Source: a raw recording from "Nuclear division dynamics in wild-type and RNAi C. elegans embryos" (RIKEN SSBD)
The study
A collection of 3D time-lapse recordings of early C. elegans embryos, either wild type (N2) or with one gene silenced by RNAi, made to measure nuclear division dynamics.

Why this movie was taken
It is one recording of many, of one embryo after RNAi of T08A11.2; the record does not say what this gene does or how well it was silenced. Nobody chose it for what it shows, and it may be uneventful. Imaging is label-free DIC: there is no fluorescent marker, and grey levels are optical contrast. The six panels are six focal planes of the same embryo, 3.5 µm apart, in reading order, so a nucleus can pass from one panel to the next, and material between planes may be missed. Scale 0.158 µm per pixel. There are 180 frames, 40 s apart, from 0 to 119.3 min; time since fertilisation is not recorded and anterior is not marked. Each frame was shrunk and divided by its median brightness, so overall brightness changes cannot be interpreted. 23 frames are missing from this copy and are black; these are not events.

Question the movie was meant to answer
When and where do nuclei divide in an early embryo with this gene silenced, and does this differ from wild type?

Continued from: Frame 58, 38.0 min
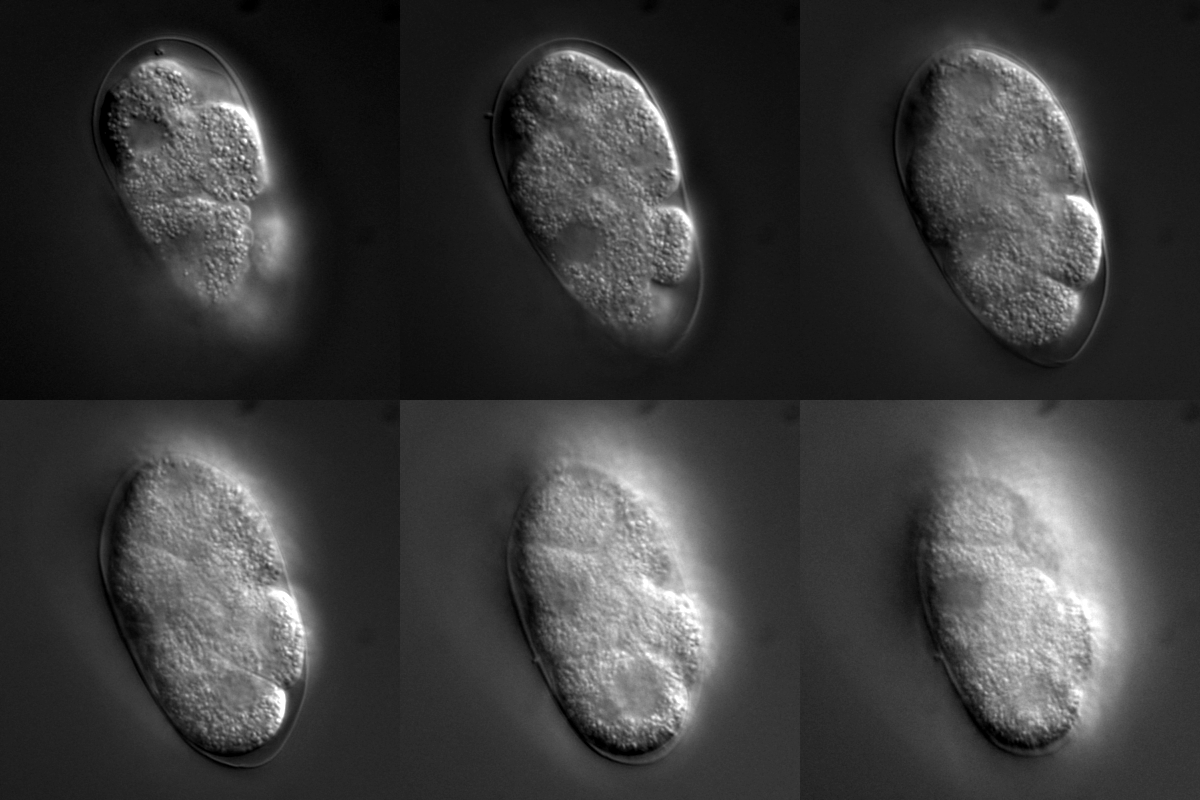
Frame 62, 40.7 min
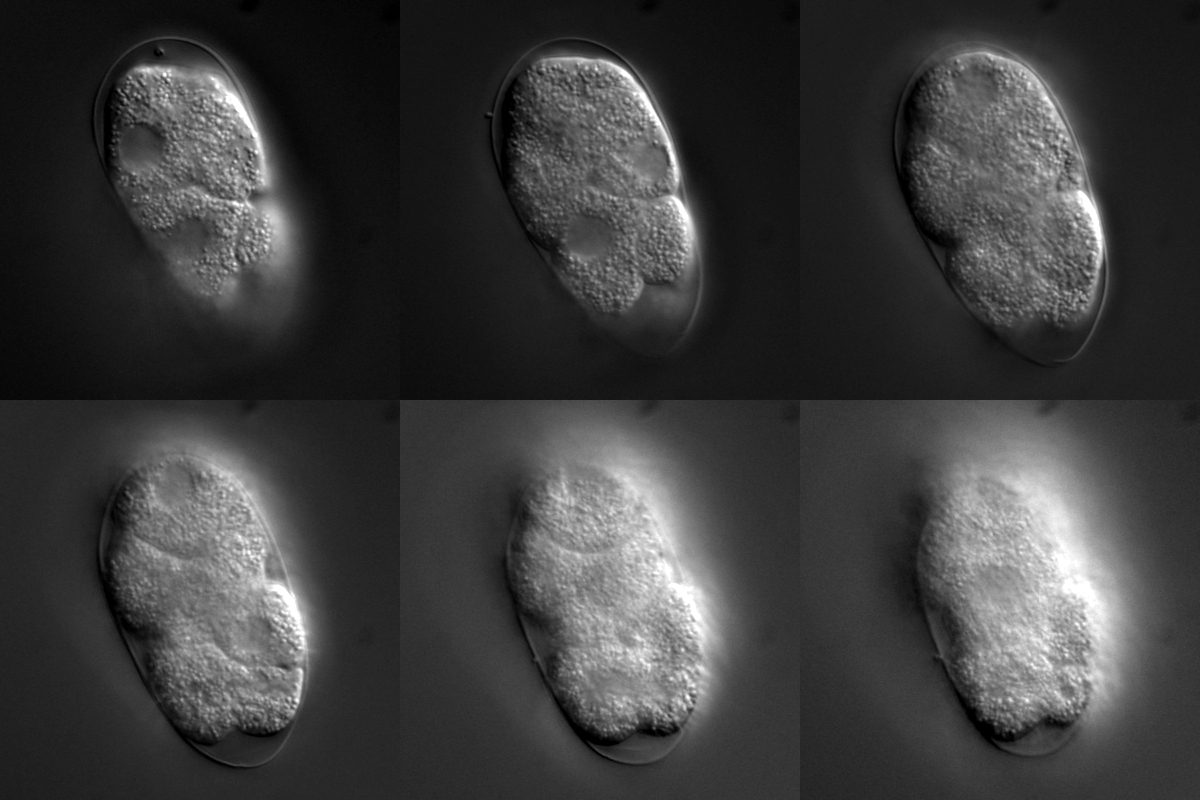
P2 has entered mitosis and is now cleaving, the last four-cell-stage blastomere to do so, taking the embryo toward eight cells. P2's round nucleus loses definition by 39.3 min. By 40.0 min it is replaced by a poorly bounded clear zone, fitting envelope breakdown and spindle formation. By 40.7 min a notch splits the posterior end in the middle and deep planes, and P2 pulls away from the shell tip. I cannot yet see a membrane right across it.

The furrow starts at the posterior tip, so the spindle is probably largely transverse. The lobe beside E is probably P3 and the dorsal one C. In wild type, P2 reverses its polarity so that P3 is born against E, which this arrangement resembles.

P2's furrow trails EMS's by about three minutes. Rounded nuclei are now clear in E and probably MS, suggesting EMS has finished mitosis. The AB daughters' nuclei have enlarged, and the anterior notch has smoothed as those cells relax in interphase. No RNAi defect is evident.

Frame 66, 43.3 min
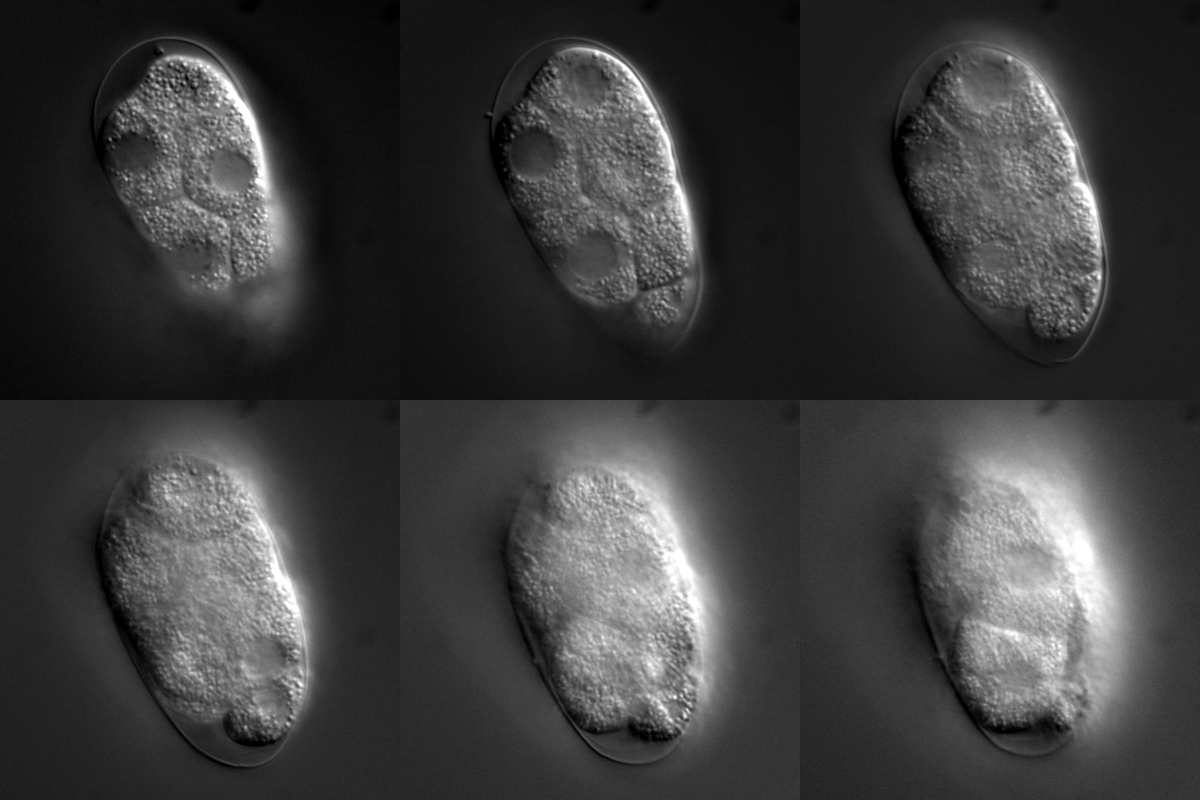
P2 has finished dividing, so the embryo now has eight cells. By 42.0 min its posterior notch has become a boundary around a small rounded cell beside E, probably P3; the larger rounded cell dorsal to it and deeper is probably C. The unequal sizes and P3's contact with E match wild type, where P2 again uses PAR polarity, now with the axis reversed. Clear areas in C and a smaller one in P3 fit re-forming nuclei.

The MS–E notch flattens as both cells relax into interphase, and MS's nucleus enlarges and rises one plane. The large AB nuclei keep their borders, so none has visibly entered mitosis.

The anterior AB cell rises and a gap reopens beside it, while the shallow AB cells lie farther posterior than their probable deep sisters. This supports the chiral skew. If the image is unmirrored and the shallow planes are nearer the viewer, they would be ABar and ABpr, the normal handedness. No RNAi defect is evident.

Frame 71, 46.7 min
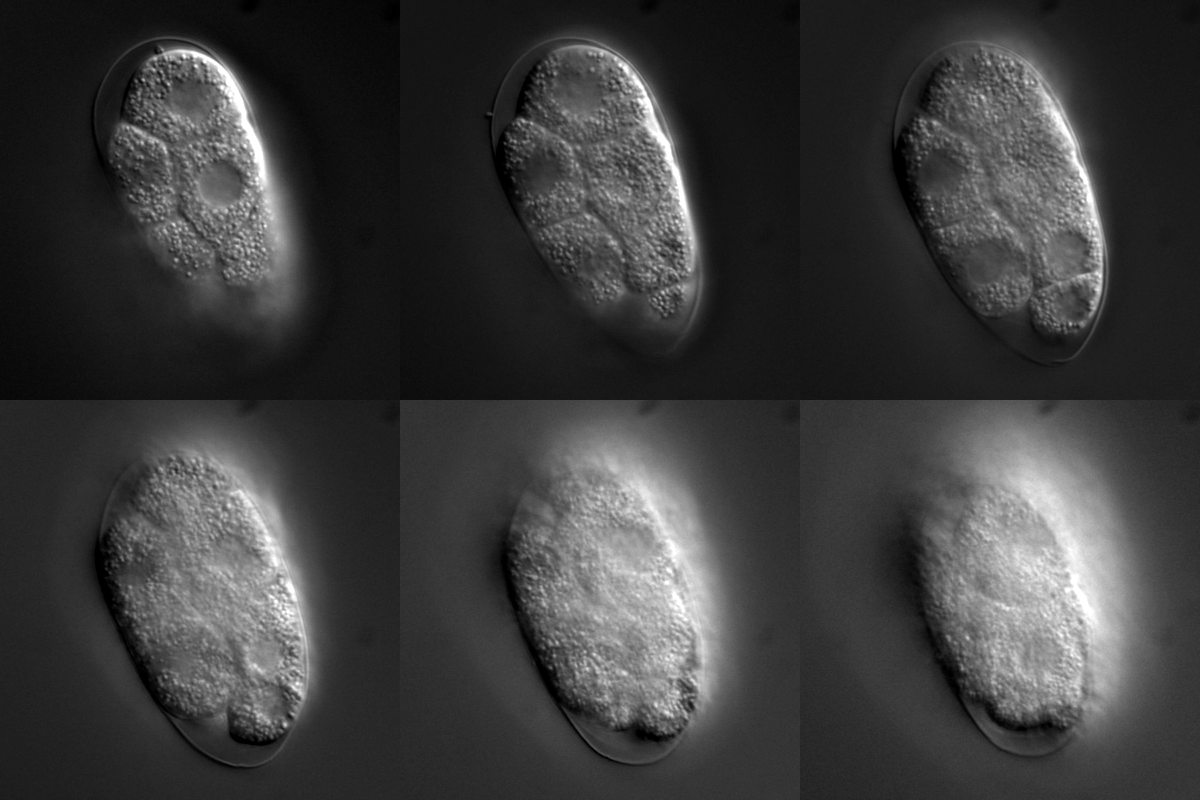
The eight cells are rolling together inside the shell without dividing, and the ventral side is turning toward the shallow planes. On the ventral flank MS keeps a crisp nucleus in the shallowest plane while it edges toward the middle of the view, E's nucleus rises from the fourth plane to the third, and P3's becomes clear in the middle planes. On the dorsal flank the presumed right AB cells, ABar and ABpr, sink by about one plane (3.5 µm). ABal, at the anterior end, rises from the second and third planes into the shallowest. Because opposite flanks move oppositely while the shell stays put, this looks like rotation about the long axis plus cell sliding, not focus drift. Cortical flows and shell confinement probably drive it.

The shallow AB cells lie posterior to their deep sisters at the start of the roll, which still fits the normal handedness if the image is unmirrored.

The AB cells in view, MS, E and P3 keep bordered nuclei. The two deepest nuclei, probably ABpl's and C's, soften by 46.7 min, which could be mitotic entry or movement out of focus. No RNAi defect is evident.

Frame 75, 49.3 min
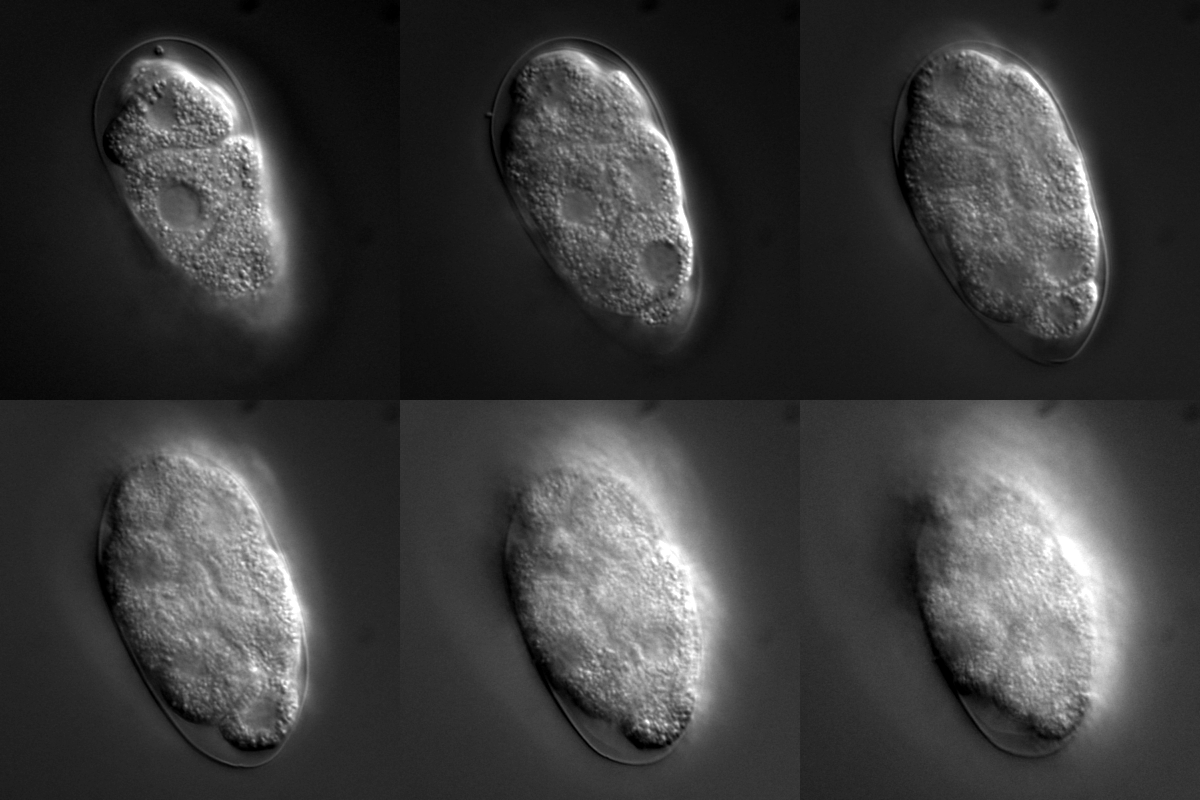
The eight-cell embryo rolls further about its long axis, bringing its ventral side to face the shallow planes, and its AB cells are entering their next mitosis. MS slides about 6 µm across the shallowest plane toward the middle of the embryo, and E's nucleus rises another plane, becoming crisp in the second and third. ABar and ABpr disappear from the shallow planes as they are carried dorsally and deeper. The shell stays put and opposite flanks again move oppositely, so this continues the earlier rotation plus sliding. Most of the shift occurs by 48.7 min.

ABal's broad nucleus is replaced by a smaller, poorly bounded clear zone. By 49.3 min the cell has rounded away from the shell and is deeply notched against MS, fitting envelope breakdown and mitotic cortical stiffening; no cleavage is evident. This comes about 16 minutes after the previous AB divisions, close to wild-type timing. MS, E and P3 keep bordered nuclei, so these lineages have not joined the AB wave; the deep AB cells remain unreadable. No RNAi defect is evident.

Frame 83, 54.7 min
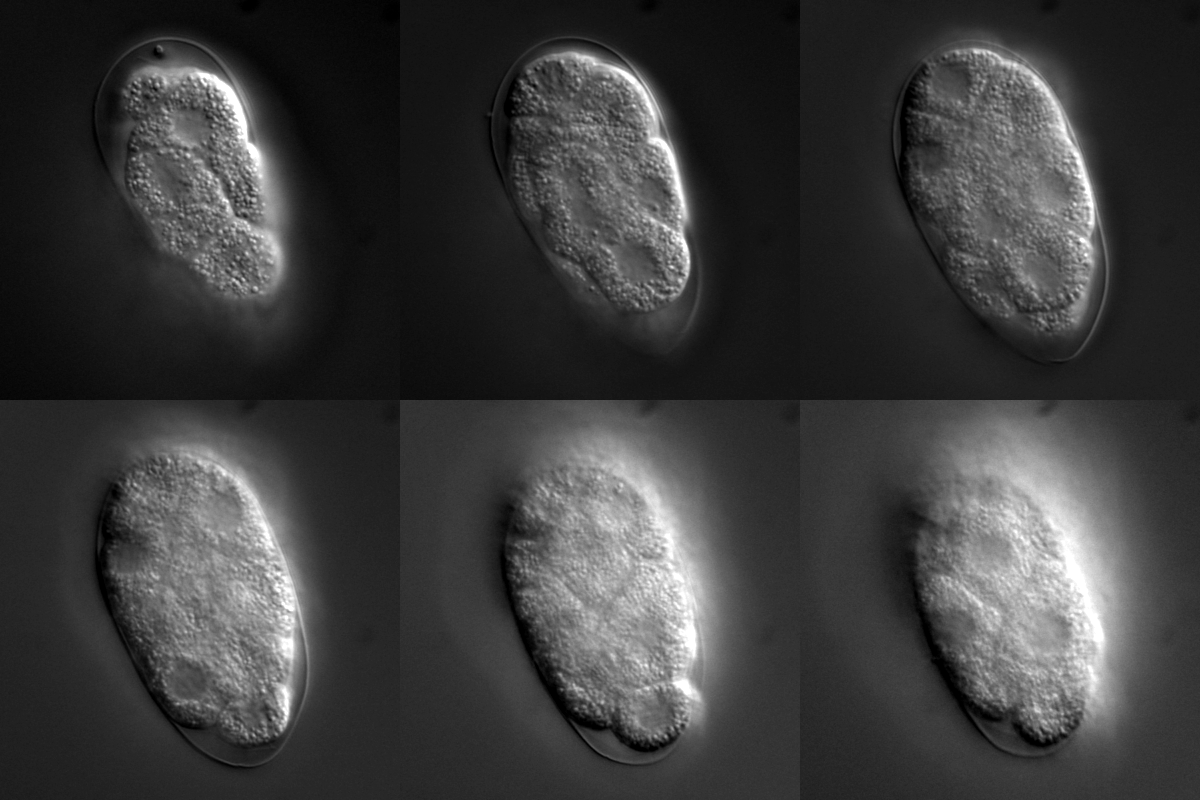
The AB lineage is completing its round of divisions, taking the embryo beyond eight cells, and MS follows it into mitosis. After 50.0 min ABal's rounded lobe gives way to smaller cells with new boundaries. By 54.7 min separate nuclei lie in the first and third anterior planes, probably in daughters rebuilding their envelopes. In the deepest plane, a diffuse clear area at 52.0 min becomes a compact nucleus by 54.0 min, suggesting that a deep AB cell has also divided. I cannot count every daughter.

MS, the large central cell in the shallowest planes, keeps a bordered nucleus until about 52 min; then its clear area softens and by 54.7 min is drawn out obliquely, fitting envelope breakdown and an elongating spindle. MS thus lags the AB wave by about four minutes, the order expected in wild type, where EMS descendants run a slower clock than AB descendants.

E, just posterior to MS, begins to lose its crisp nuclear edge, so it is probably approaching mitosis next. P3 stays rounded and undivided but sinks about a plane as repacking continues. No RNAi defect is evident.

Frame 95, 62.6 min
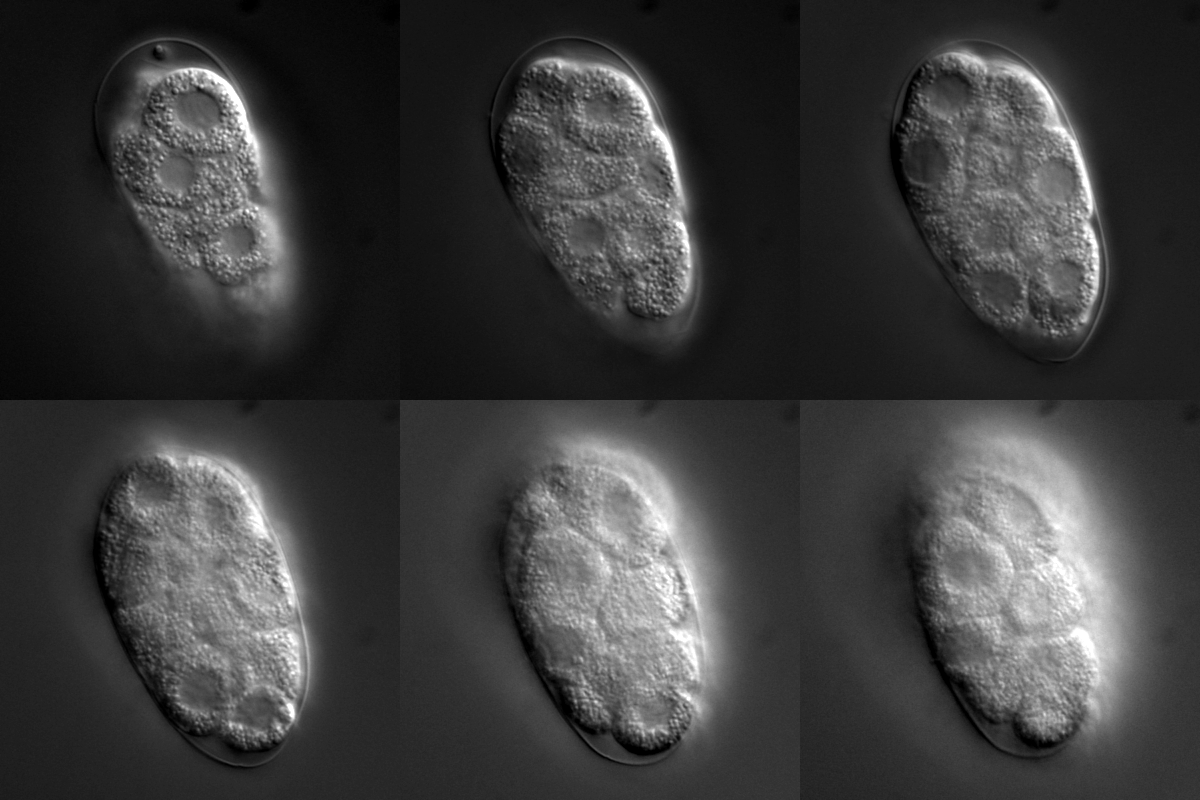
The slower lineages divide in turn after the AB round: E at about 57 min and C at about 60 min, while the other cells rebuild and enlarge their interphase nuclei. E, on the ventral posterior side, rounds up and by 56.7–57.3 min is cleft into a round anterior daughter in the shallowest plane and a posterior lobe one to two planes deeper, probably Ea and Ep. By 59–61 min both have bordered nuclei. C, in the deepest planes, shows only a large diffuse clear area by 57–59 min, and by 61.3 min a deep notch separates two cells there.

MS has also divided. Its elongated clear zone is replaced by a bordered nucleus in the shallowest plane by 55–57 min and another in the third plane and more posterior by about 58.7 min, probably MSa and MSp. The sequence AB, MS, E, C matches wild type.

The AB daughters' nuclei swell with crisp borders, probably through nuclear import in S phase or early prophase, and cell borders sharpen in the deep planes. P3 keeps its nucleus and lags, as the slower germline normally does. The embryo is probably near 15 cells, with no clear RNAi defect.

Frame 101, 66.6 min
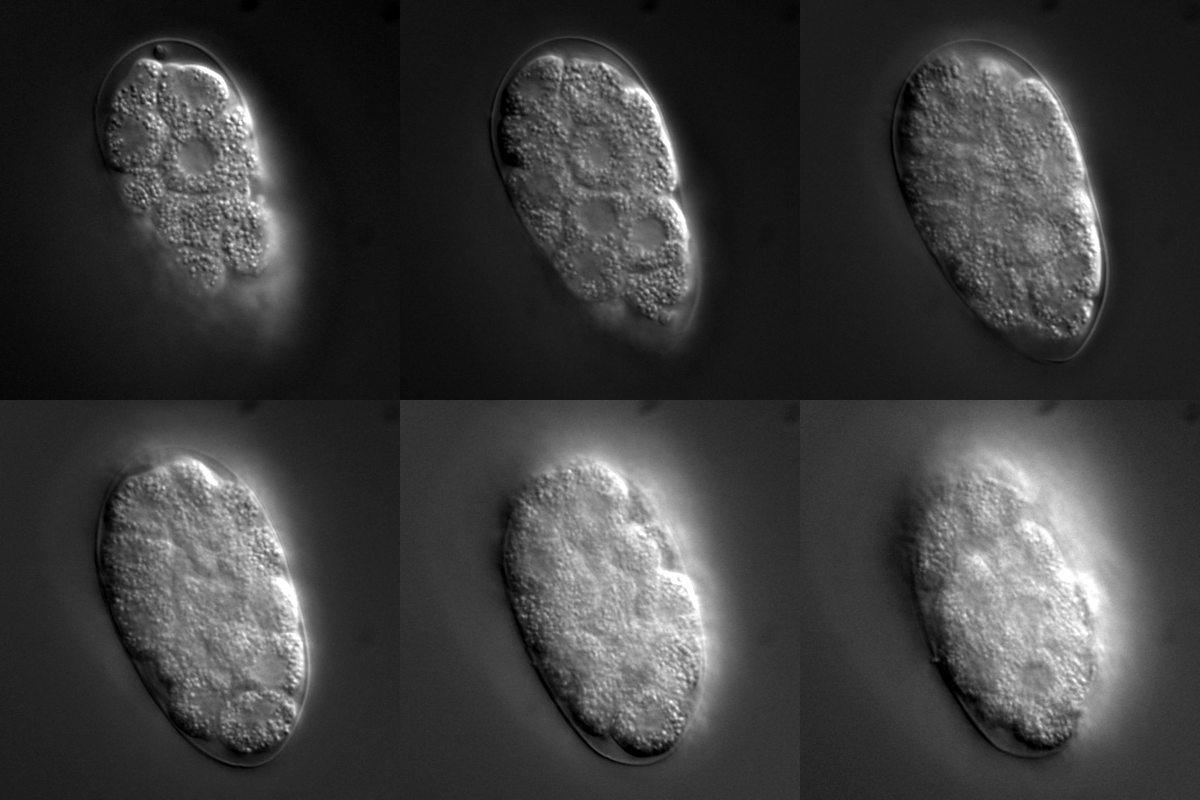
The AB-derived cells are entering another nearly synchronous mitosis, and P3 divides with them. At 62.6 min large bordered nuclei fill the middle and deep planes. Those in the anterior half of the third plane fade from 64.0 min, and the deepest plane's largest nucleus loses its border by 64.6 min, fitting envelope breakdown. By 66.6 min smaller rounded lobes, separated by notches, occupy the deep anterior region, and a cell with a clear area has risen into the shallowest plane, fitting mitotic rounding and cytokinesis. I cannot pair the daughters. The roughly 17-minute gap since the last AB round resembles wild type.

P3's nucleus blurs from about 64.0 min and becomes an oblique, poorly bounded clear zone by 65.3 min; by 66.6 min a posterior lobe is separating, so the germline cell is probably in late mitosis. That should yield P4 and D.

MSa's nucleus stays bordered in the shallowest plane, as do MSp's and Ea's, now side by side in the second. These lineages skip the AB wave because their own cycles are longer. Probable C daughters also show no clear mitosis. No clear RNAi defect is evident.

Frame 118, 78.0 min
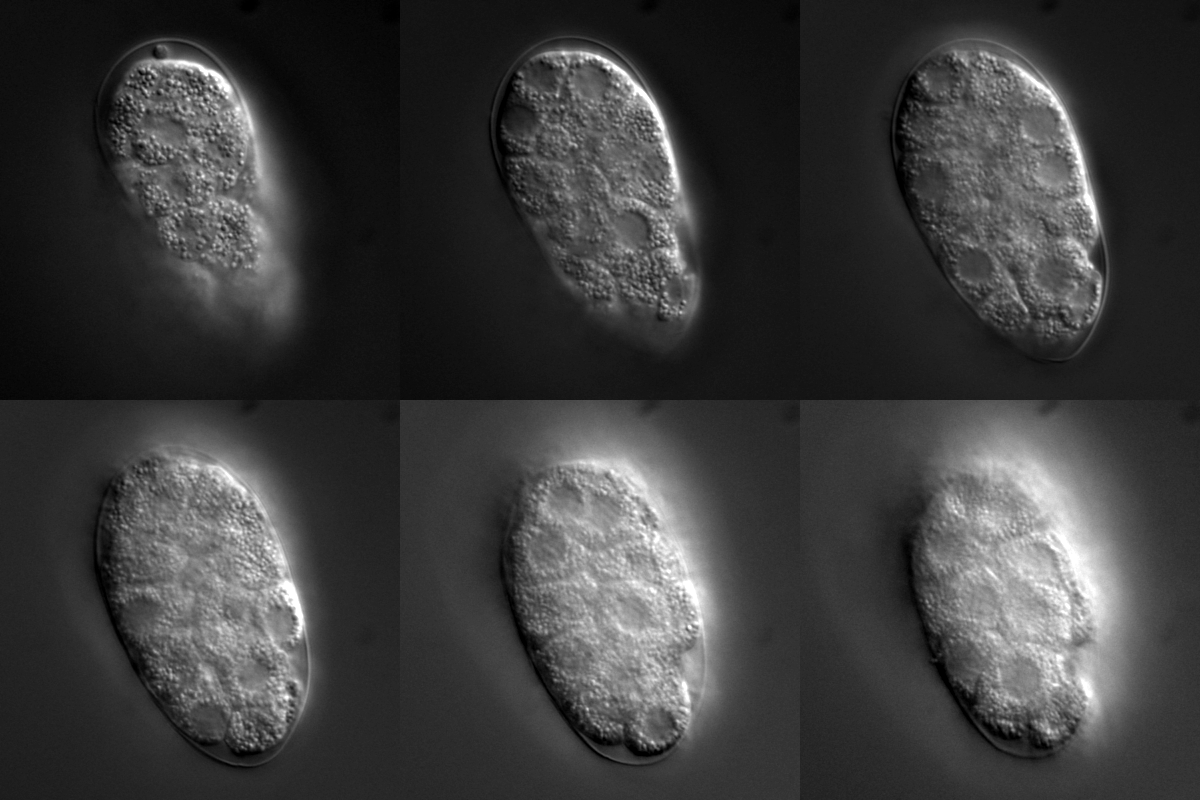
The embryo approaches the 26-cell stage, the point at which gastrulation begins in wild type (PMC3583717): P3 completes its division, the AB daughters return to interphase, and then the MS daughters divide. By 67.3–68.0 min a small cell with its own nucleus lies at the posterior end in the second and third planes and a rounded one in the fifth, probably P4 ventrally and D dorsally. From 68.6 min clear areas reappear in the deepest plane, and by 76–78 min they are enlarged, bordered nuclei in separate cells. Nuclei also line both flanks in the third plane. These AB cells are probably replicating DNA and relaxing their cortices, which would explain the smoother deep outline.

MSa's nucleus keeps its border through 72.0 min and blurs by 74.0 min as the cell becomes angular; MSp's, one plane deeper, elongates at about the same time. More and smaller clear areas follow by 77–78 min, fitting two MS divisions about 20 minutes after MS itself.

Ea keeps a large bordered nucleus in the second plane, while Ep's is sharpest in the third and fourth. Neither shows mitosis, fitting the E lineage's long cycle. No clear RNAi defect is evident.

